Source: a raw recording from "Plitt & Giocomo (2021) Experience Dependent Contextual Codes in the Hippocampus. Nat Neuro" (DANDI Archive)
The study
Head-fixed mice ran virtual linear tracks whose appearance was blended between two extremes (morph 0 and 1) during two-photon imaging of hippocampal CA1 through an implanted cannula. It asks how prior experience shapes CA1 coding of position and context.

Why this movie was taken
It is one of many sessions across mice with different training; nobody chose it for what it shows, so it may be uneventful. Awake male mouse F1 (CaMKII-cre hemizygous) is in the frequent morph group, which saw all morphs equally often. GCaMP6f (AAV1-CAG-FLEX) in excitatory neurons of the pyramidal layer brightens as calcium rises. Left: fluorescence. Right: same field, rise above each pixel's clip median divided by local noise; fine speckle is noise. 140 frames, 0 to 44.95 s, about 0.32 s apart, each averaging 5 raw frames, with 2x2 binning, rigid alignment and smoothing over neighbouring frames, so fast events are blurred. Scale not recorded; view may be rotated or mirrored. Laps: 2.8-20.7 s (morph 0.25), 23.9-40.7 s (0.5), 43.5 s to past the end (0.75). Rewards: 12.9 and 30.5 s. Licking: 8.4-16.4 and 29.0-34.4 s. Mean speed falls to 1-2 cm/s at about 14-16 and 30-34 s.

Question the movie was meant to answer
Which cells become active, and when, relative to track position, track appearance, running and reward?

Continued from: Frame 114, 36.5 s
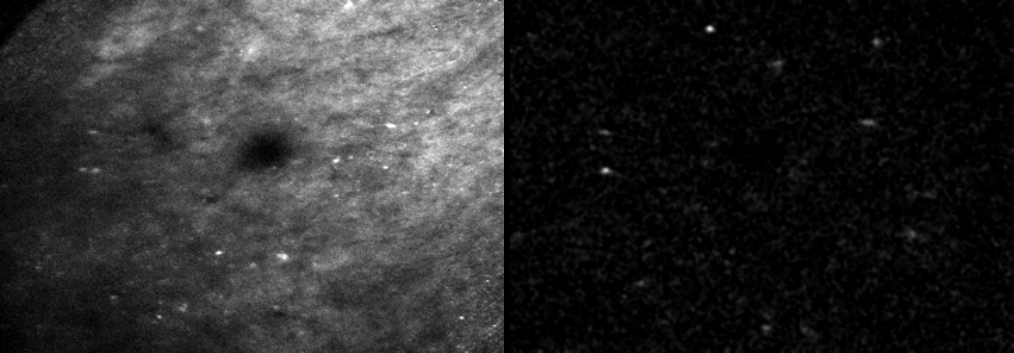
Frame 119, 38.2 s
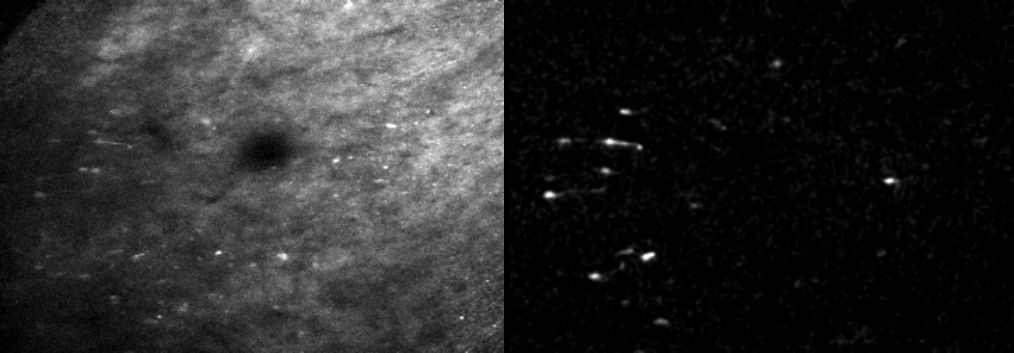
With the mouse in the last few seconds of the morph 0.5 lap, CA1 recruits its largest group since reward, mostly pyramidal cells at left and lower left. The top cell fades by 36.9 s, while an upper cell and one below-left of the dark gap peak by about 37.2 s and wane. The upper cell is the one that lit as the first lap ended near 450 cm; here it peaks near 330 cm, and it glowed weakly near 155 cm, so a fixed end-of-track field does not fit.

A left-hand cell with a short process is strong from 37.2 to 37.8 s. A far-left cell follows, lighting a long process by 37.5 s, and a third between them brightens along its process until 38.2 s. Two lower-left cells also climb to 38.2 s.

These processes run roughly parallel, as aligned apical dendrites would if the imaging plane cuts the layer obliquely. Their side-by-side activity could reflect overlapping fields, but staggered onsets and steady resting spots argue against a local surge or focus shift. Licking stopped at 34.4 s and reward came over six seconds before, so neither is an immediate trigger; position, running or distance from reward could each contribute. A right-hand cell starting by 37.8 s shows recruitment is not purely local.

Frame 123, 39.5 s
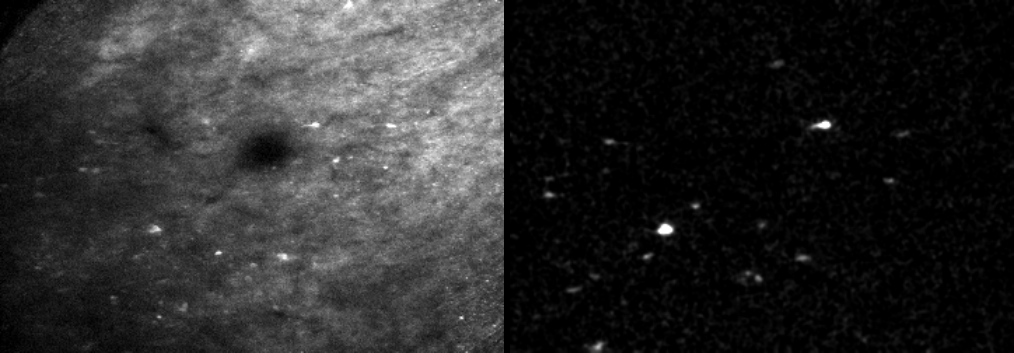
CA1 hands over from the left-side group to a smaller set of pyramidal cells as the mouse nears the end of the morph 0.5 track. The far-left cell's long process dims by 38.5 s, ahead of its soma, and the middle cell's process fades with its soma through 39.1 s, roughly as GCaMP6f decay predicts once bursting slows. The lower-left pair and the right-hand cell also wane, so the quieting is not local.

Two well-separated cells take over: one below-left of the dark gap and one above-right of it with a tapering process, probably a dendrite. Both are faint at 38.8 s, strong by 39.1 s and bright in raw fluorescence at 39.5 s, consistent with vigorous bursting. Weaker cells below the gap follow.

Neither was active as the first lap ended, so a shared end-of-track field is not supported. The above-right cell is the one that fired strongly between laps at 23.0 s, and the below-left cell fired at 5.5 s, early on morph 0.25, at about 80 cm instead of the present 400 cm or so. Both therefore respond in more than one setting, through morph-dependent fields, several fields or variable firing. Their paired onset could also reflect common input.

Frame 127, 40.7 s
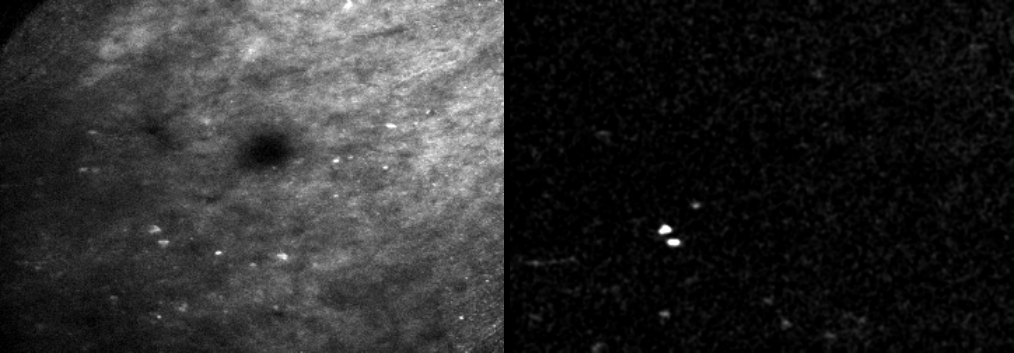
CA1 activity narrows to two adjacent pyramidal cells as the morph 0.5 lap ends, while nearly every other responder falls quiet. The cell above-right of the dark gap loses its tapering process by 40.1 s and its soma by 40.7 s, as GCaMP6f decay predicts once bursting stops. Its partner below-left of the gap stays bright past 40.4 s and is only slightly smaller at 40.7 s, so it probably kept bursting. Their paired onset may have shared an input, but their durations did not.

A close neighbour of that persistent cell is faint at 39.8 s, strong by 40.1 s and brightest at 40.7 s, also in raw fluorescence. The two are separate cells: the neighbour fired strongly by itself at 25.9-28.5 s, near 90 cm on this same lap. It thus bursts in two distant stretches of one track, by having two fields or by following something other than place. The neighbour rises before the lap ends, so leaving the track did not start it. The weaker cells below the gap vanish by about 40.1 s, and a bottom-edge cell fades later, echoing the quieting around the first lap's end.

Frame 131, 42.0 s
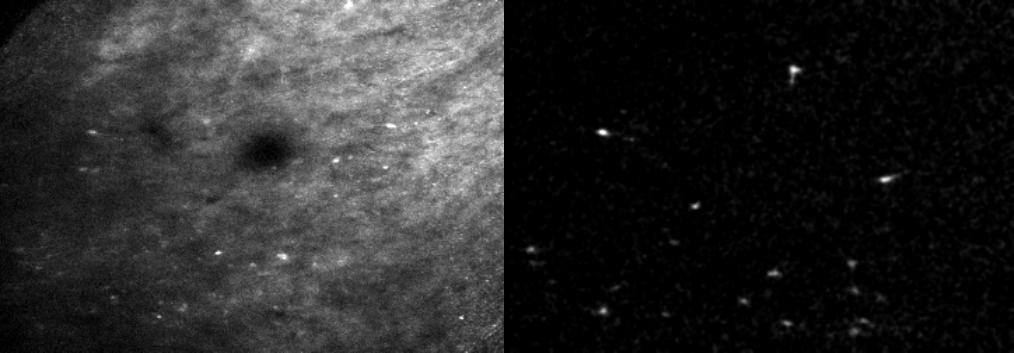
CA1 restarts between laps without the near-silent pause that followed the first lap. The two end-of-track pyramidal cells drop out in turn: the earlier starter is faint by 41.4 s, while its neighbour stays strong until then and is nearly gone by 42.0 s. This delayed decline fits separate cells whose bursting ended at different times.

A left-hand cell jumps from barely visible to bright by 41.1 s, with processes on both sides that are probably dendrites. These fade before its soma, as calcium usually does in thin branches. It is the cell that glowed around both earlier track entries, so it has now been active near all three passages between laps, most strongly here. A lower-left edge cell with a thin process also strengthens, then yields to the cell just above it; the former is the streak seen at the first lap's entry, just after that lap began. An upper cell follows from 41.4 s and a right-hand cell by 42.0 s.

The next track begins at 43.5 s, so its appearance cannot have recruited them. Between-lap cues or running could; a replay-like burst might explain the 41.1 s onsets, but not the whole staggered sequence. The recurring left-hand cell favours the between-lap setting for at least part of this activity.

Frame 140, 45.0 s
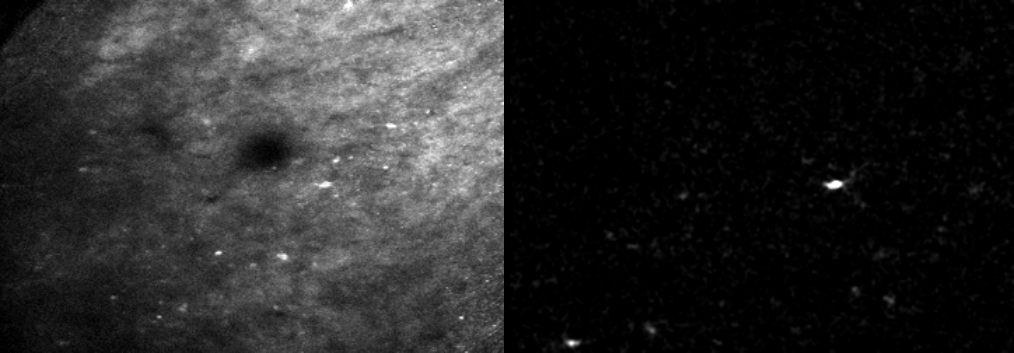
CA1 passes from a broad between-lap group to a sparse active set dominated by one pyramidal cell as the morph 0.75 track begins. The upper cell is nearly gone by 42.7 s, and the right-hand cell follows by 43.3 s, as GCaMP6f decay predicts once bursting stops. Two lower-left cells strengthen instead, one by 42.7 s and the other by 43.0 s, and weaken by 44.0 s. Two of the left-side cells from 37-38 s, including the far-left one with the long process, also glow again near 43.0 s. All rise before the track starts at 43.5 s, so its appearance cannot have recruited them.

A cell below-right of the dark gap, not evident at 44.0 s, is intense by 44.6 s and remains so at 45.0 s, with fine branches that are probably dendrites. Its raw fluorescence also jumps, supporting vigorous bursting, possibly with a dendritic plateau potential. A bottom-edge cell also strengthens.

The dominant cell is not new: it fired more weakly at 28.8 s on morph 0.5, near 210 cm, and stayed quiet at both earlier entries. Its early burst here could be a morph-dependent shift of field, a second field or lap-to-lap variability, and one partial lap cannot separate these.

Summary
CA1 pyramidal neurons combine CA3 and entorhinal input under local inhibition, so only a few burst at once. Each burst admits calcium, which GCaMP6f reports for several hundred milliseconds. Throughout the movie, small groups of cells took turns while the neuropil wavered by only a few percent, as successive place fields would produce.

On the morph 0.25 lap, groups handed over every second or two. Several strong responders peaked at about 10.7-12.0 s and faded before the 12.9 s reward. As the mouse slowed, a few cells stayed active for seconds, and turnover resumed by 17.8 s. Activity thinned near lap end, then restarted between laps by 22.3 s.

The morph 0.5 lap repeated this pattern, but mostly with other cells, or the same cells at other positions: sequences while running, recruitment before and around the 30.5 s reward, a persistent set during slowing, and a large left-side group at 37-38 s. Two adjacent cells ended the lap. Others fired between laps, before one cell dominated early morph 0.75 at 44.6-45.0 s.

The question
Partly. The movie shows clearly when cells become active, but not what each encodes. Turnover was low while the mouse nearly stood still, most clearly at 32-34 s, and resumed with running, which fits position or running better than elapsed time. Firing at one fixed track position is only weakly supported. A cell with a long curved process fired near 205 cm on morph 0.25 and 175 cm on morph 0.5, but several other cells recurred more than 100 cm away. Morph selectivity is unresolved, with one complete lap at each of two morphs and a fragment of a third. Rewards came at about 340 and 264 cm, which partly separates reward from place: two cells followed reward and not position. Reward cannot have started the responses at 10.7-12.0 or 30.1 s, which precede delivery. Reward, licking and stopping remain confounded with one another.

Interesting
1. The same gap-edge cell peaked about two and three seconds after the two rewards (14.6 and 33.6 s), and the same top cell about five seconds after each (18.4 and 35.6 s), at positions about 80 and 105 cm apart. In other mice, some CA1 fields move with the reward (PMC12229899). These cells may code reward, stopping or setting off again, though remapping between morphs could mimic this. Identity is clear, meaning moderate confidence; the wider population shows no clear reward alignment. Move or omit rewards within one morph and compare with unrewarded stops.

2. The cell that became intense at 44.6 s, with fine branches, had fired more weakly at 28.8 s, about 210 cm along morph 0.5, but now fired soon after entry. Plateau potentials can move existing fields in CA1 (PMC8776257), so one could be relocating this field, although morph selectivity or variability could look the same. Low confidence. Follow it over later laps at each morph; faster dendritic imaging or intracellular recording could test for a plateau.

3. Staggered groups fired between laps, starting before track onset (22.3-23.0 and 41.1-42.0 s), and one left-hand cell was active around all three track entries. They could code the between-lap setting, running or elapsed time. Activity is clear, its meaning uncertain. Vary the interval's duration and cues, track speed, and record the field potential to check for replay-associated ripples.

